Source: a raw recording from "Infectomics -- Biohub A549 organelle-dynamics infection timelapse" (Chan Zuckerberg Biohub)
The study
Live A549 human lung adenocarcinoma cells carrying fluorescent reporters were imaged in 3D over time on Mantis, a combined label-free and light-sheet microscope. With this marker the archive holds 45 dengue fields (MOI 5, five wells) and 9 uninfected control fields (one well).

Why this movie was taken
It is one field of that collection, from dengue well B4, not chosen for what it shows. Left: fluorescence, green = TOMM20 (mitochondria), magenta = pAL40 (viral infection reporter). From general knowledge, not the record, flavivirus sensors of this kind are anchored in the endoplasmic reticulum and move into the nucleus once the viral protease cuts them. Right: label-free phase of the same field, one plane. 67 frames, 30 min apart, from 4 h to 37 h after infection (taking the archive's 'hours post perturbation' as the first frame); virus addition is not filmed. 0.227 µm per pixel. Fluorescence is a projection that may not span the cells' whole depth, shown with gamma 0.7 and fixed contrast; the brightest parts can saturate. Bleaching, drift and focus are uncorrected. Fields of one well can overlap, so they are not independent replicates.

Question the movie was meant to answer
Do reporter signal, mitochondria and cell appearance change over time in dengue-exposed cells, and if so when and in which cells?

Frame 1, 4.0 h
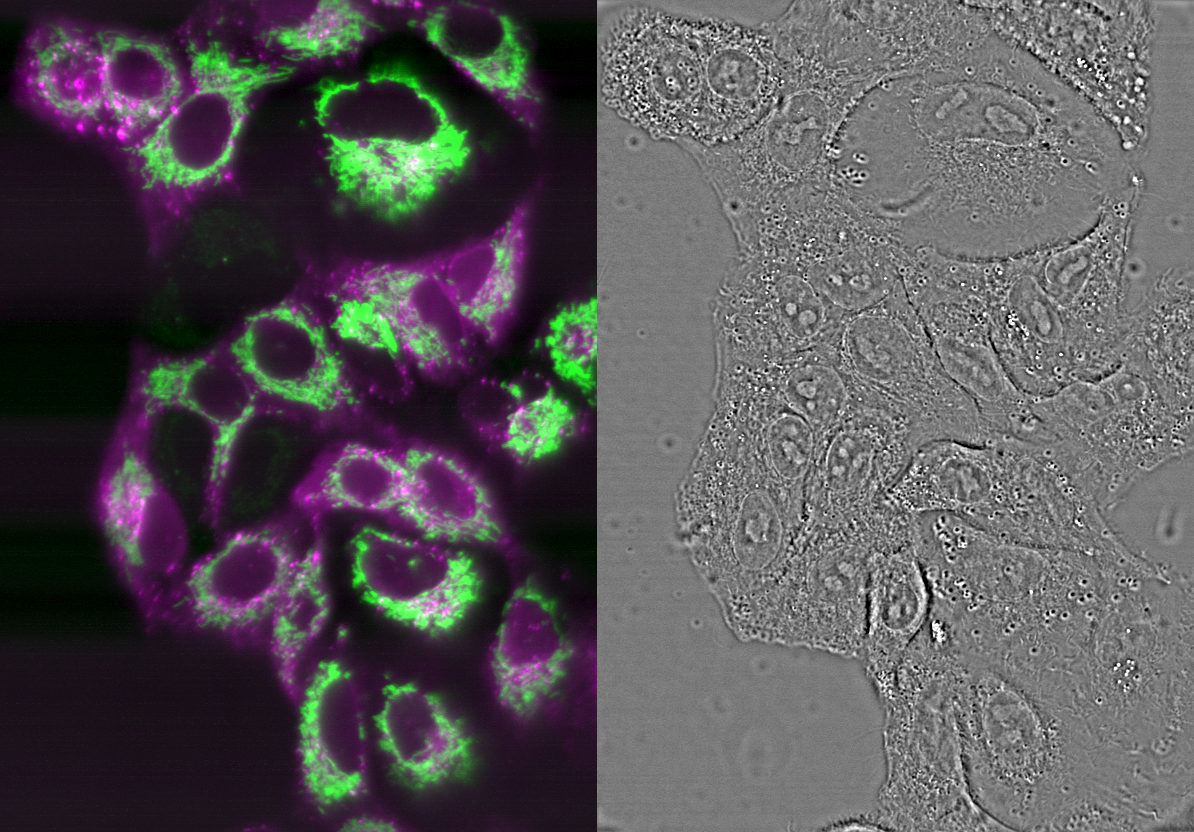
These A549 cells, a lung carcinoma epithelial line, form a cohesive island with free edges, and each carries two reporters. TOMM20, part of the import complex in the mitochondrial outer membrane, outlines a network that makes ATP and serves as a platform for antiviral MAVS signalling. pAL40 should report infection: dengue enters by endocytosis, its RNA is translated at the ER, and the viral NS2B-NS3 protease that cuts the polyprotein would probably also release the sensor into the nucleus. The experiment asks whether and when each cell makes that switch, and whether its mitochondria and form change with it.

At 4 h most cells look uninfected or too early to tell. pAL40 lies mainly in the cytoplasm, with scattered puncta, around darker nuclei. A few nuclei, such as one at the island's left edge, already hold diffuse signal; this could be baseline leakage or out-of-focus cytoplasm, so it is not yet evidence of cleavage. Mitochondria are threadlike and gathered around nuclei, often heavier on one side. The cells express the reporters unequally: some are nearly dark, so their infection could go unreported, while a giant, flat cell has very strong TOMM20. Phase shows spread cells with intact nuclei, clear nucleoli and variable numbers of vesicles or lipid droplets, without obvious widespread cell damage.

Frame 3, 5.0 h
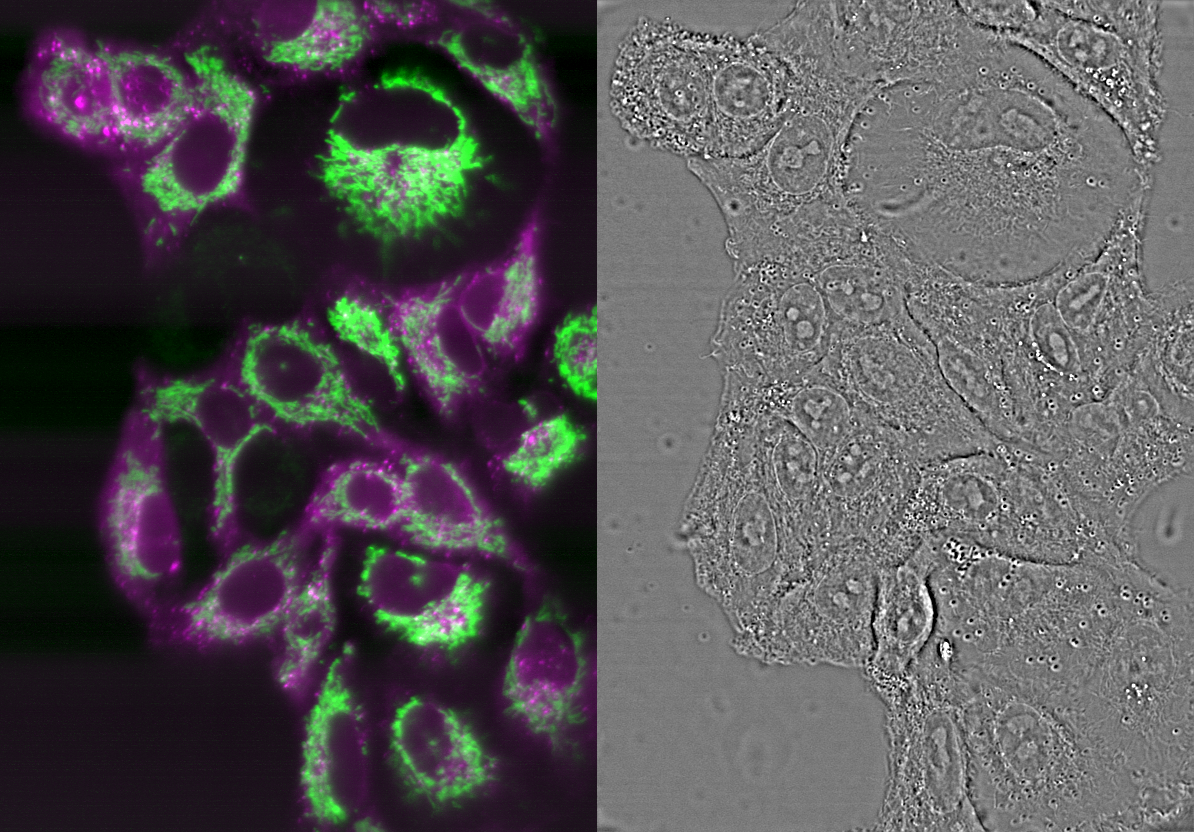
The cells remain in the pre-cleavage state or below what the sensor can detect. pAL40 stays mainly cytoplasmic with scattered puncta, and no nucleus fills convincingly. The left-edge nucleus was already diffuse and is little changed, which favours baseline signal but does not prove it. A slightly fuller nucleus in the granular pair at the island's upper left could be a focus effect. This is unsurprising at 5 h, when incoming dengue genomes would have made little protease.

The mitochondria are redistributing. In the giant cell, TOMM20-labelled threads fan farther from the nucleus around a small mitochondria-poor spot beside it. That spot is probably the centrosome–Golgi region, with microtubule motors carrying mitochondria outward along radial tracks. A smaller mid-island cell likewise draws its perinuclear network into a tail toward its neighbours. Both networks stay filamentous, so this looks like ordinary transport and cell reshaping rather than infection-linked fragmentation. Phase shows intact nuclei and only modest edge movement.

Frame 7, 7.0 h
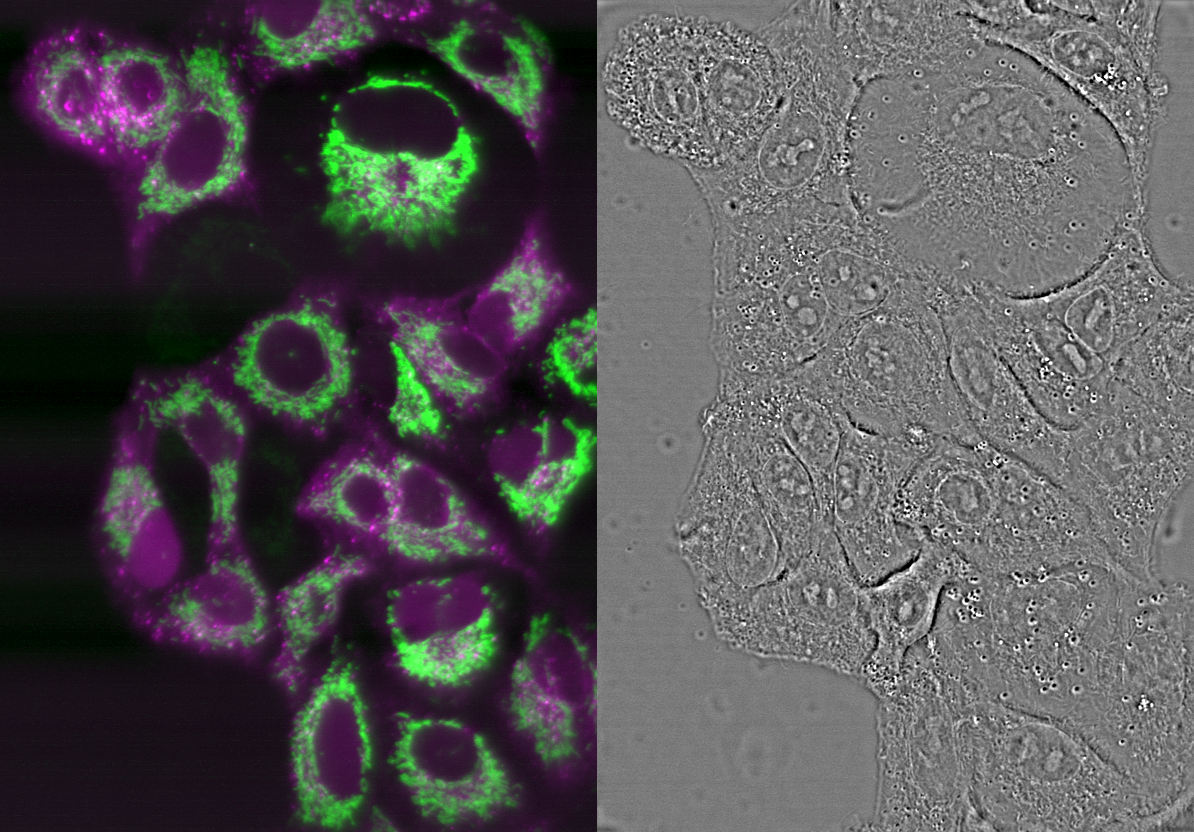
The left-edge cell is the first convincing candidate for the switch. Its nucleus fills from about 5.5 to 7 h until pAL40 is uniform there and at least as bright as in the surrounding cytoplasm, up from less than half at 4 h. This revises the earlier preference for baseline signal. The sustained rise fits viral protease releasing the sensor for nuclear import, from early translation of incoming genomes, though nuclear leakage or movement through focus could still contribute. A similar ER-anchored dengue sensor began moving to the nucleus at about 8 h in other cells, and not in mock cells (PMC9640912). Nuclei in the strong-TOMM20 cell in the lower island, in a cell near the right edge and in one of the paired cells above it brighten more weakly, so they remain provisional; most others are unchanged.

Mitochondria do not respond in one common way. The mid-island cell draws its tail back into an even perinuclear ring, so that spread was transient, whereas the giant cell's fan keeps the reach it gained by 5 h. The left-edge cell keeps an intact nucleus in phase and shows no obvious mitochondrial collapse: any cleavage there precedes visible damage.

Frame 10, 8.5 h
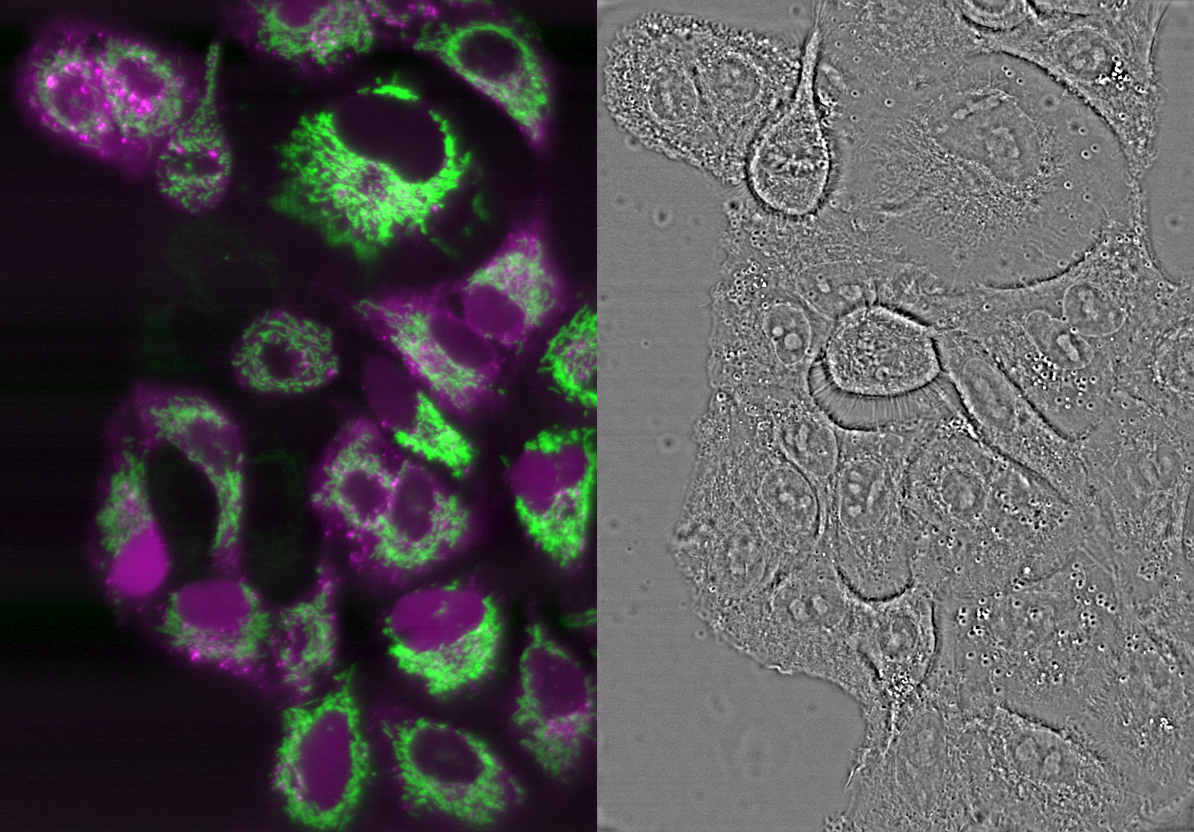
Nuclear pAL40 is rising in more cells, so viral protease activity is probably becoming detectable beyond the left-edge cell. That cell's nucleus brightens further, to about twice its cytoplasm, its lower neighbour fills between 7 and 8 h, and the three provisional nuclei strengthen. In the compact, strongly TOMM20-labelled mid-island cell, whose mitochondria are packed at one end of the nucleus, that nucleus also becomes faintly visible, though it may have moved into focus. Cleaved sensor accumulating by nuclear import would explain these sustained, unsynchronised rises. Mitochondria in the responding cells stay filamentous.

Separately, two cells round up between 8.0 and 8.5 h: the ring-shaped mid-island cell, trailing retraction fibres, and the cell beside the granular pair, now a teardrop with a tail. Both lose their clear round nuclear outline, and phase hints at a central bar in the teardrop. Mitotic entry is likeliest: adhesions loosen, the envelope breaks down and mitochondria disperse as threads. Without blebs or fragmentation, death is less likely, but division is not yet visible. Envelope breakdown would make nuclear pAL40 uninterpretable in these cells for now.

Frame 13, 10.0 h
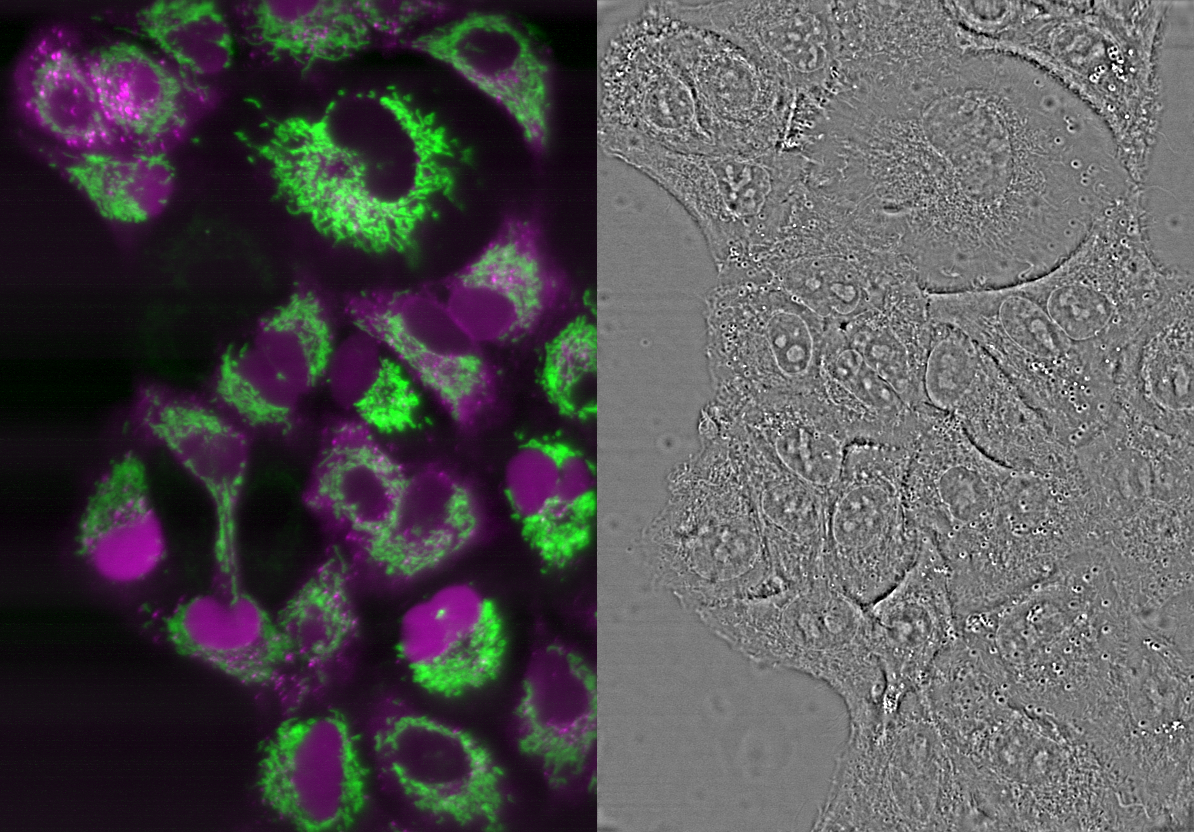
Both rounded cells complete mitosis, confirming the mitotic reading. By 9.0 h each has become two daughters sharing the mother's mitochondria; the teardrop's pair sits far apart, one near each end of its former tail. They respread by 9.5–10 h, and phase shows re-formed nuclei with several nucleoli. At this stage, cells exposed to dengue can still divide.

Diffuse pAL40 fills the daughter nuclei by 10 h. It could be cleaved sensor re-imported after the envelope re-formed, or soluble sensor trapped by it, so division alone is not evidence of infection.

In the non-dividing responders nuclear pAL40 stays high and strengthens in the strong-TOMM20 lower-island cell and in the left-edge cell's lower neighbour. Their nuclei become notched, as does the one near the right edge. A growing perinuclear membrane compartment could press inward, as flaviviruses can cause, but the pAL40-dark giant cell's nucleus is also indented, so ordinary crowding by the centrosome or mitochondria remains possible. TOMM20 threads persist, clustering tightly on one side of several responders.

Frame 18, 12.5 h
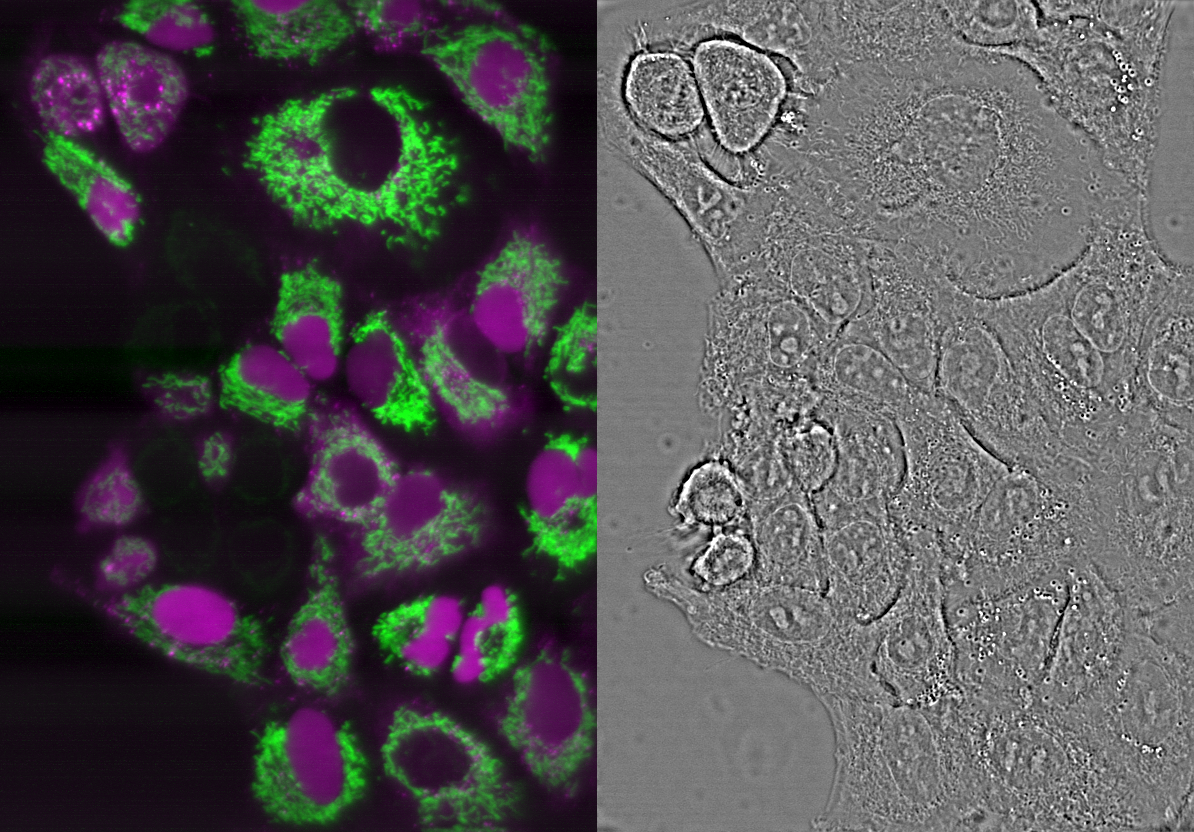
Cell division now dominates, and even cells with strong nuclear pAL40 complete it. The strong-TOMM20 lower-island cell loses its bright nuclear signal at 11 h as its mitochondria scatter, pinches in two by 11.5 h, and has brightly filled daughter nuclei by 12 h. Envelope breakdown probably released the nuclear pool, which was then re-imported rapidly; new cleavage is not required. The left-edge cell follows, with nuclear signal dispersed at 12 h and two rounded daughters by 12.5 h. The tailed cell rounds up and probably divides too, while two nearly reporter-dark cells divided around 10.5–11 h.

The granular pair splits into two states before it rounds together at 12.5 h, probably entering mitosis: the cell nearer the giant cell fills its nucleus with pAL40 by 11–12 h, while its partner keeps a dark nucleus among bright cytoplasmic puncta. Without division, pAL40 also fills the nucleus beside the giant cell's upper right, and more weakly that of the small cell next to the left-edge cell's lower neighbour, consistent with spreading protease activity. The giant cell stays dark. The lower neighbour's nuclear notch smoothed out by 10.5 h, which weakens my earlier suggestion of a persistent viral membrane compartment. Interphase mitochondria remain threadlike.

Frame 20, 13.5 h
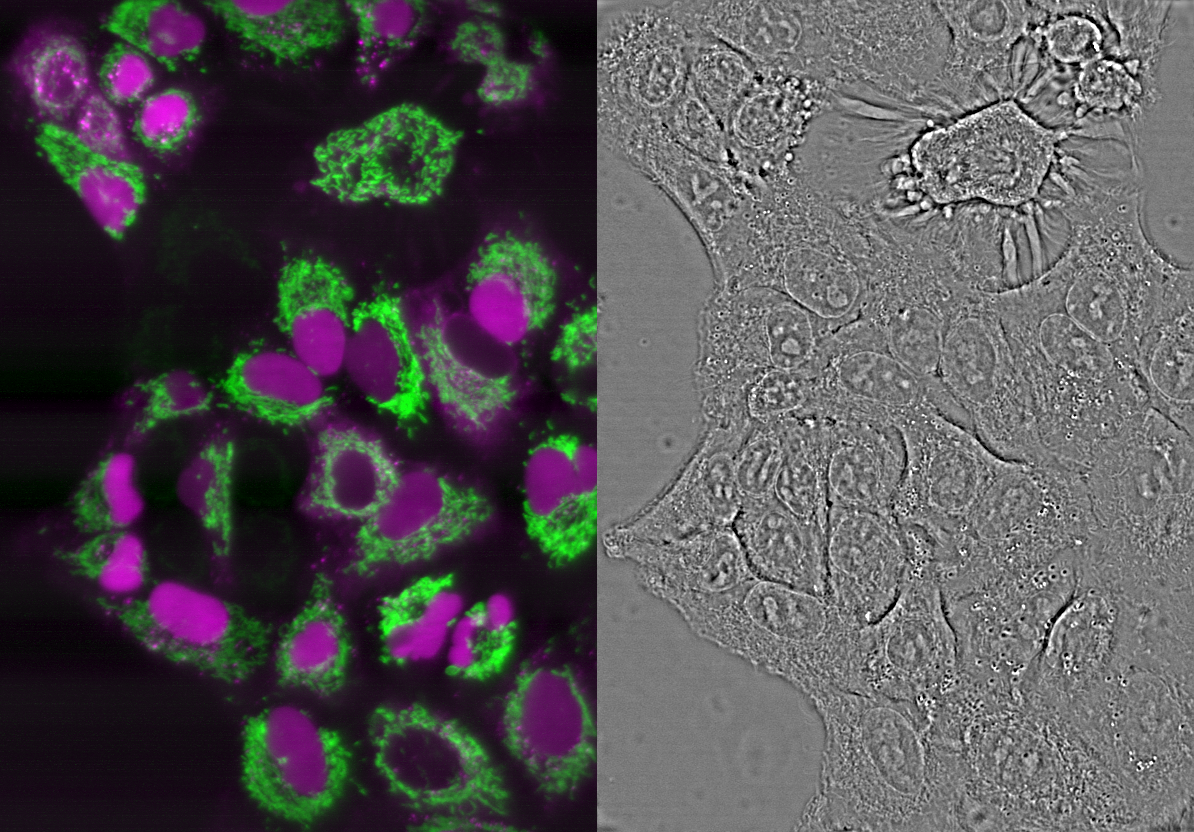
Mitosis continues, and the granular pair now offers a useful comparison: both mothers divide by 13.0–13.5 h, but two of the four daughters have bright pAL40-filled nuclei while the other two stay granular and mainly cytoplasmic. Exiting mitosis therefore does not fill every nucleus equally. The bright daughters lie where the mother whose nucleus had already filled divided, and the granular ones where her dark-nucleus partner did, so each probably inherited its mother's state: cleaved sensor made before mitosis is shared out and re-imported. The left-edge cell's daughters refill their nuclei by 13.0 h and respread by 13.5 h, again consistent with rapid re-import.

The responder beside the giant cell's upper right retracts, loses its nuclear pool and is two rounded cells by 13.5 h.

The giant cell probably enters mitosis. Its TOMM20 network first scatters as short pieces across the cell, then the cell contracts sharply onto retraction fibres. In other cells, CDK1 activates Drp1 to fragment mitochondria at this stage. Marginal blebs leave stress or death possible, so this fragmentation should not be attributed to dengue.

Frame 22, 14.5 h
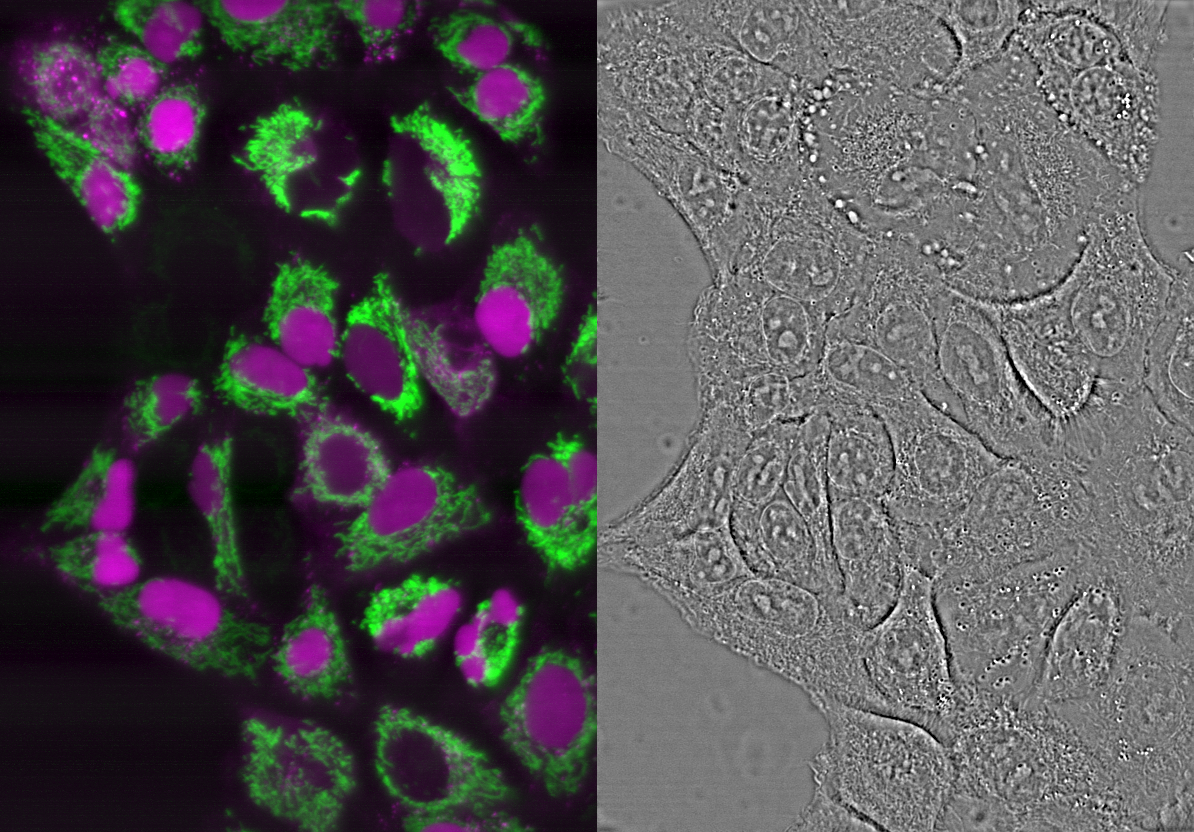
The giant cell has divided, confirming mitosis and ruling out the death I left open: two daughters with separate TOMM20 networks are present by 14.0 h, and phase shows them flattened again, with surface blebs and debris still around them. By 14.5 h their mitochondria are threadlike and gathered mainly on the sides facing away from each other. The earlier fragmentation was therefore reversible, probably through fusion after mitotic exit. Their nuclei hold only faint pAL40, in keeping with the mother's low reporter expression, so they say little about infection.

The small daughters beside them refill their nuclei with pAL40 by 14.0 h and respread, again consistent with rapid re-import. The granular daughters still do not fill uniformly, which makes slow re-import a weaker explanation for their difference from their bright neighbours.

At the island's lower edge, a responder abruptly loses its nuclear pool at 14.5 h while its mitochondria spread across it, probably because its envelope is breaking down. The mostly cytoplasmic-pAL40 cell at mid-island retracts and loses its clear nuclear outline, perhaps also entering mitosis.

